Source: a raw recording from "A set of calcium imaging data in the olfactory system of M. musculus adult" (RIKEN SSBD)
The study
In vivo two-photon imaging of GCaMP signals at several stages of the mouse olfactory system, comparing activity during nasal airflow and during odors at several dilutions.

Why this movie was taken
It is one trial of a concentration series with odor mixtures and blanks, not selected for what it shows. A living, tracheotomized adult mouse receives artificial sniffing, one cycle per 0.6 s (inferred). GCaMP3, brighter when calcium rises, is in mitral/tufted cells of the olfactory bulb; that these are dendrites in glomeruli is inferred. The odor is a mixture containing valeraldehyde, 1:100, read from the file label; proportions are unknown. Stimulus times were not recorded; odor onset at about 55 s is inferred from signal timing in sampled trials of the series. Both panels show the same 509 x 24 µm strip, 0.66 µm per pixel. Top: gray fluorescence, lightly smoothed. Bottom: dF/F against the 48-53 s mean, with 4 µm blur: black no change, red +30%, yellow +80%, white +150% or more, blue -25%, cyan -50%. The 207 frames, 0.106 s apart, each average 3 scans and cover 48.0-69.8 s of a 73 s recording. Detector offset, motion and bleaching are uncorrected.

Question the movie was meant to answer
Does fluorescence along the strip change during the trial, and if so where, when and in which direction?

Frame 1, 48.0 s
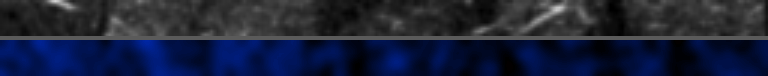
Mitral and tufted cells, the output neurons of the olfactory bulb, carry GCaMP3 here, so their fluorescence reports calcium. In the mouse bulb, each of these cells usually sends one apical dendrite into a single glomerulus, where it branches into a tuft and receives glutamate from sensory axons sharing one odorant receptor. Periglomerular and short-axon cells add inhibition, so an odor can excite some glomeruli and suppress others. The strip probably crosses several glomeruli: finely textured patches of neuropil are separated by darker gaps that may be unlabelled cell bodies or vessels, and a few bright oblique processes look like dendrites running between or into tufts.

Because the mouse breathes through a tracheal opening, artificial sniffs set its nasal airflow. Airflow alone can drive some sensory neurons, which are mechanosensitive in other work, so the bulb need not be silent before odor. The valeraldehyde mixture, expected near 55 s, will test which tufts depart from this state, and in which direction.

The tufts now sit slightly below their own 48–53 s average almost everywhere, with no patch active on its own. So shared a dip could be a low phase of the sniff cycle, but one frame cannot separate that from slow drift or motion.

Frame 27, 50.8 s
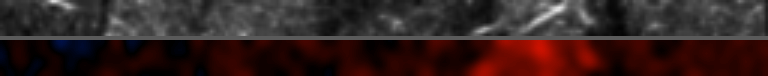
Before the expected odor, the tufts are already active, swinging together, and at least one patch adds a burst of its own. The neuropil around the bright oblique dendrites has just peaked at about 20% above its mean near 50.7 s, after dipping slightly more than its neighbours at 49.8 s. The rise fills a domain about 80 µm across and fades beyond its edges, including at the dark gap on one side. That is about the size of a mouse glomerulus, so the tufts here probably share sensory input. The patch beyond that gap exceeds its neighbours only slightly near 49.4 s, so the two patches do not burst together.

Under the burst, the whole strip swings about 5–10% either side of its mean. Its lows at 48.5, 49.2, 49.8 and 50.3 s are about 0.6 s apart, matching the inferred sniff cycle and making the opening dip a trough, not slow drift. Mouse mitral and tufted calcium follows the sniff without added odor in other work (PMC7378796), so airflow-driven receptor input is a likely cause. The burst rides on one of these shared peaks, which suggests extra drive in a single sniff. The dendrites hold their positions, which argues against sideways motion.

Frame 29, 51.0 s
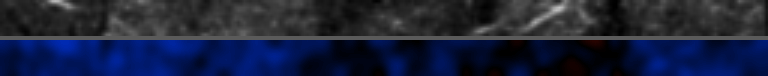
The burst in the patch around the oblique dendrites ends within about 0.2 s. Its tufts drop from roughly 15–20% above their mean to about 6% at 50.9 s, then to just below their mean. The other tufts fall as well, from slightly above average to about 5–10% below, most clearly toward both ends of the strip. The patch therefore loses its own burst on top of a shared fall, and stays slightly higher than most of its neighbours to the end.

The shared low falls about 0.6 s after the one at 50.3 s, so a pause in airflow-driven input between artificial sniffs probably produces it, as calcium is pumped out of the dendrites. The speed does not rule this out: purified GCaMP3 releases calcium with a half-time of about 0.13 s at body temperature (rate in PMC4630588), so it can lose much of a small signal within this fall. A small focus shift could still contribute, but the dendrites keep their place and their contrast against the neuropil. With no odor expected yet, this dip should not be read as odor-driven inhibition.

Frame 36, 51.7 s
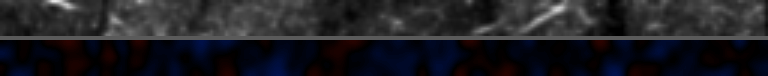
The tufts pass through another shared rise and fall and end close to their mean, with no lasting change before the expected odor. Most of the strip climbs from its 51.0 s low to about 5% above average by 51.2–51.3 s, then is low again by 51.5–51.6 s. These lows continue the series seen since the start, about 0.6 s apart, so the tufts are following a steady, probably sniff-set rhythm. Breathing-related focus shifts would need the same period to imitate it.

The end patch with the short bright process, about 70 µm of it in view, departs slightly from this pattern. Its neuropil reaches about 10% near 51.3 s and is still about 8% up at 51.4 s, when the tufts across the dark border have fallen back. A lag this small, across so sharp a border, suggests a separate glomerulus with its own receptor latency. The bright process swings by at least as much as its neuropil and keeps time with the tufts across the border, so it may belong to cells of that neighbouring group.

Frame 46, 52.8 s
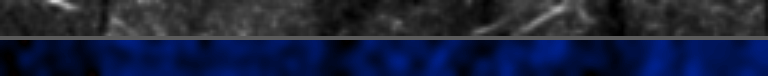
The tufts keep swinging together without settling at a new level, and the sniff rhythm is now well established. Most rise at 51.9 s, are low by 52.2 s, rise along nearly the whole strip at 52.4 s and fall again by 52.8 s. With the earlier troughs, the lows since 48.5 s recur about every 0.6 s, matching the inferred sniff cycle. A blank trial of the same series carries the same rhythm at similar size for 40 s, so it needs no added odor. Airflow-driven receptor input is the likely source. The mouse's own breathing could add focus movement if it ran at the same pace, but the dendrites shift sideways by less than about 0.2 µm.

Timing differs slightly between patches. At 52.0 s the tufts around the oblique dendrites are already low while the end patch with the short bright process is still slightly high, as it was at 51.4 s. That modestly supports separate input or timing there. The broad low at 52.8 s precedes the expected odor, so it is not evidence of odor-driven inhibition.

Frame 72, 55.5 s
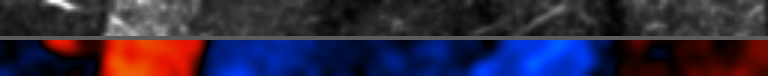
Odor-driven input has probably arrived: one group of tufts is strongly excited while others dim. Between 55.3 and 55.5 s, the neuropil just across the dark border from the end patch goes from its mean to about 35% above. This domain, about 60–65 µm wide, stops abruptly within neuropil that looked continuous at rest, revealing two probable glomeruli with different inputs. Receptor neurons tuned to the mixture probably release glutamate onto these tufts. A focus shift would hardly brighten one tuft and dim its neighbour across so sharp a line.

The short bright process also rises while most neuropil around it does not, so it probably belongs to the excited group's cells. Tufts at the opposite end brighten weakly, by about 5%.

The tufts around the oblique dendrites fall about 20% below their mean, the dendrites themselves nearly 30%, and those across the sharp line about 14%. Lateral inhibition could deepen this, but the oblique patch had run 5–15% low since about 54 s, before the excitation. Its earlier burst raised its baseline by only about 1%, too little to explain the fall.

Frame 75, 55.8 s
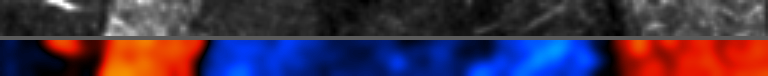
A second group of tufts, beyond the dark gap next to the oblique dendrites, is now strongly excited. Its weak rise at 55.5 s had partly faded by 55.7 s; then at least 95 µm of it, up to the edge of view, jumps together to about 30% above its mean within one 0.1 s frame. This is probably another glomerulus whose receptor neurons respond to the mixture later, through lower sensitivity or slower odor access. The first group eases slightly, then climbs to about 40–45% in the same frame. Both could be receiving the next sniff's input, though sniff onsets were not recorded.

The tufts around the oblique dendrites stay suppressed, at about 26% below their mean. Their fall slightly deepens before the second group fires, so that group's strong excitation cannot have started it. In a much more dilute trial (1:2700), these tufts dim by 15–20% with no clear excitation of either group, so the loss does not require strong output from the groups seen here. Reduced receptor input is a real alternative to lateral inhibition: in other work, most suppressed mitral and tufted responses came with less glutamate release onto them (PMC8059884). Opposite changes across the gap again argue against a uniform focus shift. The short bright process stays elevated without marked activation of the neuropil around it.

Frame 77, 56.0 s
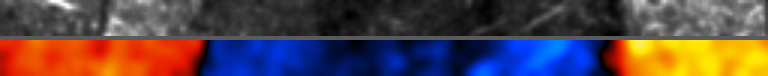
A third group of tufts now joins the response: the end patch around the short bright process, which had stayed near baseline, climbs to about 15% above its mean at 55.9 s and 40% at 56.0 s. Its neighbour across the dark border holds at about 40%, so this is probably a separate glomerulus recruited later, not signal spreading from next door. Three domains have thus fired in sequence, as expected if their receptors differ in sensitivity or odor access, though local inhibition could also delay the end patch. The bright process rises only modestly while the neuropil around it catches up. It shares the earlier group's timing, so it may be one of that group's dendrites.

The second group keeps climbing, to about 70%, while the tufts around the oblique dendrites remain about 25% low. Their suppression does not deepen as excitation grows, so any inhibition may be saturated, their receptor input may already be at its floor, or their calcium signal may have little room left to fall.

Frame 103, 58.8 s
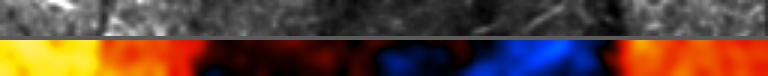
The excited tufts now pulse with the sniff, and their pulses fall into two opposed phases. The first group swings between about 20% and 50% every 0.6 s and the second more widely, peaking together near 57.1, 57.7 and 58.4 s. From about 57.4 s, the end patch and the tufts just across the sharp line from the first group peak roughly 0.2–0.3 s later. Before odor all these tufts rose together, so odor has split them, probably through different receptor latencies within the sniff or alternating inhibition.

The second group also weakens: its peaks decline from about 84% to 63–73% and its troughs from about 50% to 30%, as receptor adaptation would predict. The first group holds. The last-recruited end patch becomes the strongest, reaching about 100% at 57.4–58.1 s and still 75–95% later, so late onset did not mean weak drive. Its bright process rises less than the surrounding neuropil, which still fits a different cell of origin.

Suppression lifts in one patch and persists in another. The tufts across the sharp line stay about 15–20% low until 56.5 s and pulse at or above their mean from about 57.3 s. Those around the oblique dendrites ease only to 13–20% low. That difference argues against bleaching or one uniform inhibitory signal.

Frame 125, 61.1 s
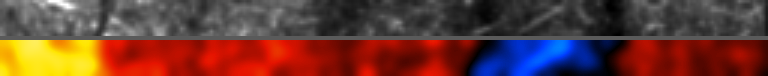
The responding tufts keep their two opposing rhythms, probably set by different phases of the sniff. The first and second groups are high at 59.5, 60.2 and 60.7–60.8 s (about 45–60%), when the end patch and the tufts across the sharp line are low. Near 59.3 and 61.1 s the pattern reverses. Opposite swings on either side of a border are hard to explain by a uniform focus shift. Different receptor latencies within each sniff, or inhibition that alternates between glomeruli, could produce them. The cycle stays near 0.6 s, but where each sniff begins is unknown.

The middle tufts are also creeping from near their mean to about 15–20% above, and the weakly suppressed area next to them vanishes by 60.4 s. This fits slow recruitment or fading inhibition. Only the tufts around the oblique dendrites remain about 15–20% low, and their dendrites about 30%, so their suppression is local and lasting. The second group goes on fading: its peaks fall from about 60% to 50%, and at 61.1 s it reaches only about 15%, its lowest since recruitment. The trough is deep, but the steady loss across sniffs points to adaptation or falling drive beneath it.

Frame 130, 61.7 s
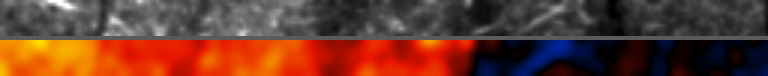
The most lasting suppression lifts abruptly. The tufts around the oblique dendrites climb from about 18% below their mean to near it between 61.1 and 61.3 s, then slip slightly low again by 61.7 s. Inhibition may have been released, or background input may have returned with a sniff, so the suppression was long-lasting but not fixed. The oblique dendrites themselves stay about 12% low while the neuropil around them recovers, so they may lag it or belong to other cells.

The second group fades from about 15% to its mean by 61.7 s, now missing its usual high phase, which supports loss of drive over a single deep trough. The end patch eases from about 80% to 55–60%. These changes could mean that the odor is leaving. In three other odor trials of the series, including a 1:2700 dilution, the middle tufts also rise near 61–62 s, while in the blank they hardly change, which suggests a shared event such as odor offset, although no offset was recorded. Here the middle tufts reach about 30–35% and those across the sharp line about 40%. The first group dips at 61.5 s as those neighbours peak, so opposing timing persists across that border.

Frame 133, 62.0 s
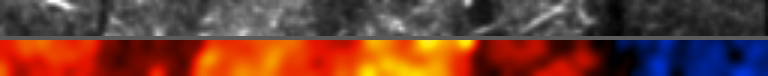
The response map is close to inverting: early-excited tufts lose calcium signal while tufts that were suppressed or slow to respond gain it. The first group falls from about 30% to 15%, although a low here is due in its sniff cycle. The end patch drops from about 55% to 33%, more than its earlier troughs. The second group slides from its mean to about 11% below, so it is now depressed rather than merely at a sniff trough. Adapted receptor input, odor leaving, or inhibition from still-active glomeruli could each do this.

The middle tufts climb to about 60%, those across the sharp line to about 45%, and those around the oblique dendrites go from slightly low to about 18% above their mean. An off-response or rebound as odor leaves would fit, as would fading inhibition from the early groups or late receptor input; odor offset was not recorded. The oblique dendrites recover with their neuropil, weakening the idea that they belong to other cells. The abrupt borders and opposite directions point to glomerulus-specific changes rather than focus.

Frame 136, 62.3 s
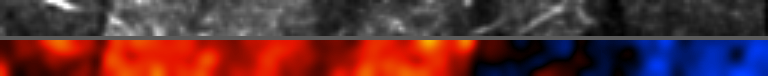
The first group of tufts is re-excited while the tufts in nearly every other domain lose calcium signal. Its neuropil is still at about 15% at 62.1 s, then rises to roughly 35% by 62.3 s, mostly within one 0.1 s frame and ending at the dark border. Its lows near 61.5 and 62.0–62.1 s fit the 0.6 s cycle, so this is the next sniff-driven pulse, though weaker than its 50% peaks before 61 s.

Meanwhile the end patch falls from about 33% to 17%, and the middle tufts from nearly 60% to 35%. The short bright process holds near 40% while the neuropil around it fades, which again suggests that it belongs to the first group's cells.

The tufts around the oblique dendrites drop from about 20% to their mean, so their gain was brief. The second group sits about 15% below, with no pulse of its own. Different sniff phases or alternating inhibition could explain the opposition; a uniform focus shift could not.

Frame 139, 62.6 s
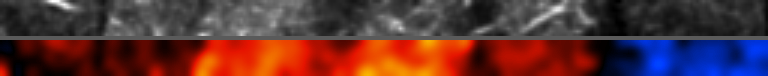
The tufts swap phase again: the first group loses its calcium signal while its neighbours gain. The first group slides from about 35% above its mean to 10%, falling in every frame. The tufts across the sharp line climb from about 20% to 37%, so the border within the neuropil reappears. Another low about 0.6 s after the last fits input arriving with each sniff, and the neighbours' rise fits receptors with a different latency or inhibition alternating between glomeruli.

The middle tufts recover from about 34% to 43%. The tufts around the oblique dendrites first dip slightly, then reach about 18% above their mean, so their gain near 62.0 s was the first of two pulses rather than a single brief event. Sniff-driven input probably now reaches them.

The short bright process falls to about 17% with the first group, supporting a shared origin, although the end patch fades too. The second group stays about 17% low without joining either phase. Losing the rhythm as well as the signal suggests that airflow input no longer drives it, so its suppression now looks sustained.

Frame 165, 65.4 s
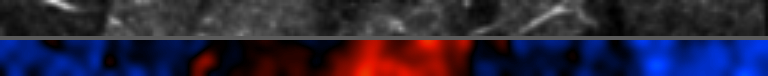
The early-excited tufts lose their drive and the response winds down toward the middle tufts, probably because odor input is ending or the receptor neurons have adapted. The end patch is near its mean by 63.0 s and about 10% below by 65.4 s, with hardly any rhythm left. The first group's sniff-linked pulses shrink step by step, peaking at about 29%, 20%, 11% and 5% between 62.8 and 64.6 s, and the tufts sit slightly below their mean by 65 s.

The short bright process still pulses to about 23–30% through 64.0 s, while its surrounding neuropil is at or near its mean, then fades with the first group. This strengthens their probable shared origin.

The tufts across the sharp line keep pulsing, from peaks of about 33% down to 22% with troughs near their mean, and those around the oblique dendrites swing about 10% either side of theirs. The middle tufts stay highest, at about 20–40%, which argues against uniform bleaching or focus loss. The second group stays about 18% low and almost motionless while its neighbours pulse, so its input or excitability, not the imaging, has changed. It remains low after the first group and end patch have quieted, so ongoing inhibition driven by those two is a less likely cause; after-inhibition or lost receptor input fits better.

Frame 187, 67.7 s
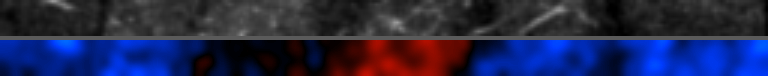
The three tuft groups that led the odor response now share a lasting depression of calcium signal. The first group sinks from about 8% to 15% below its mean, the end patch stays about 11–16% low with its bright process falling further, to about 24% below, and the second group remains 18–20% low. After-inhibition, or receptor neurons so adapted that they no longer relay airflow input, would fit; in other work, habituation after a longer, 30 s odor was traced mainly to the receptor neurons (PMC4585128). The middle tufts stay about 15–30% above their mean, so uniform bleaching alone cannot explain the depression.

The other tufts still pulse about every 0.6 s. Those across the sharp line reach about 23% at 65.7 s and those around the oblique dendrites about 15% at 65.7 and 66.2 s; both return to near their means by 66.5 s and rise weakly again at 66.8 s. The first group dims very slightly as its neighbours brighten, so glomerulus-specific input or inhibition persists.

By 67.7 s the tufts around the oblique dendrites drop to about 16% below their mean and the middle tufts ease too. This could be a sniff trough or fading drive. The oblique patch also sinks slowly by a similar amount in a blank trial, so part of its decline need not follow odor.

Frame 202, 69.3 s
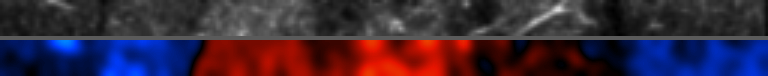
The middle tufts, those across the sharp line and those around the oblique dendrites keep pulsing together, which marks the fall at 67.7 s as mainly a sniff trough. All three rise by 67.9–68.0 s, dip near 68.3 s, peak again at 68.6 s, dip by 69.0 s and recover by 69.3 s, matching the 0.6 s cycle. The middle tufts briefly reach about 33%, while those around the oblique dendrites only swing from about 12% below their mean to 6% above it. Sniff-driven airflow input probably persists here, perhaps with residual odor or fading inhibition.

The three early-responding groups remain depressed: the first about 15–20% low, the second about 14–20%, and the end patch about 10–15%. Their pulses are weak: the first group's reach only a few percent although its neighbour across the sharp line swings by about 15–20%, and the second group barely moves. A uniform focus shift is therefore unlikely to explain the pulsing. Receptor adaptation or lasting inhibition could mute these glomeruli; neither is directly visible. Near the movie's end, the bulb has not returned to its pre-odor pattern.

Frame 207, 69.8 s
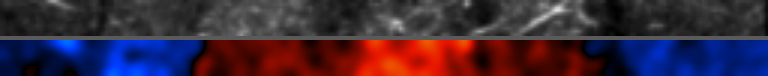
The tufts go through one more pulse in the same three domains, so sniff-locked airflow input probably still drives them as the movie ends. Those across the sharp line fall from about 17% above their mean to around it by 69.6 s and regain about 12% by 69.8 s. This low follows the one at 69.0 s by roughly one 0.6 s cycle. The middle tufts dip to about 18% and start back up one frame earlier, reaching about 30%. The tufts around the oblique dendrites swing only about 10% either side of their mean, and their dendrites rise and fall with the neuropil without a clear change in contrast, which gives no sign of a focus shift.

The first group barely takes part, staying about 17–20% low, while the second group and end patch remain about 10–15% low. The glomeruli that responded first and most strongly thus end depressed, and the late-recruited middle tufts end elevated. Receptor adaptation or lasting inhibition could explain the depression; calcium imaging of these tufts alone cannot separate them.

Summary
Mitral and tufted cell dendrites, probably in several glomeruli, receive receptor-neuron input shaped by local inhibition; GCaMP3 reports the resulting calcium. From 48 to 55 s, the tufts swung together by about 5–10% every 0.6 s, as they also did in a blank trial, consistent with sniff-driven airflow input, and the patch around the oblique dendrites burst once, to about 20%, near 50.7 s. Around the expected odor onset, three domains were excited in sequence: the first group from 55.4 s, the second at 55.8 s and the end patch at 56.0 s, which reached about 100% by 57.4 s. Odor split the shared rhythm: the first and second groups pulsed nearly half a cycle out of step with the end patch and the tufts across the sharp line. The tufts around the oblique dendrites stayed about 15–25% low until about 61.2 s, and the second group faded sniff by sniff. From about 61 to 65 s, the map largely inverted: early responders fell to or below their means, while the middle tufts, recruited slowly, rose to about 60% at 62.0 s. At 69.8 s, early responders remained depressed and nearly without rhythm, and the middle tufts elevated. Adaptation, odor clearance and lasting inhibition are all possible causes.

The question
Yes: the tufts change fluorescence clearly, in both directions and by domain. Small shared swings before 55 s (48.0 and 52.8 s frames) give way to local excitation from about 55.4 s. At 61.1 s, the end patch is strongly elevated while the tufts around the oblique dendrites are suppressed. By 62.6 s, those tufts are elevated and the second group is suppressed; at 69.8 s, all three early responders are low and the middle tufts high. The movie clearly answers where, when and in which direction. The blank trial shows the shared rhythm but none of the large local excitation, which ties that excitation to odor. The movie only partly answers why: stimulus and sniff times were not recorded, the oblique patch can sink slowly without odor, and uncorrected detector offset and bleaching affect small changes and exact percentages.

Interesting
1. Early responders end depressed while late ones stay elevated (61.1, 62.6 and 69.8 s frames). The second group even loses its sniff rhythm while its neighbours keep theirs. Receptor adaptation or lasting inhibition could cause this. I am confident of the reversal but not its cause. The middle tufts also rise near 61–62 s in three other odor trials, so odor offset may trigger part of it. Imaging receptor-axon calcium or glutamate alongside the tufts, with recorded odor times and longer recordings, could separate these.

2. The first group and its neighbours across the sharp line move together before odor but pulse in opposition from about 57 s, still clear at 62.3–62.6 s. Their inputs may arrive at different sniff phases, or inhibition may alternate. I am confident of the opposition, which also appears with a benzaldehyde mixture at 1:100 and 1:300, but not of its cause. Faster imaging with recorded sniff times, changed sniff rates and local GABA-receptor block would test it.

3. The tufts around the oblique dendrites dim before the second group fires, recover abruptly near 61.2 s, then pulse. They also dim at 1:2700, when the first and second groups hardly respond. Lateral inhibition may be released, or background receptor input may be lost and return; in other work suppressed tufts usually lost glutamate input (PMC8059884). The suppression is clear; its mechanism is uncertain. Repeated trials, single mixture components, glutamate imaging and GABA-receptor block would help.

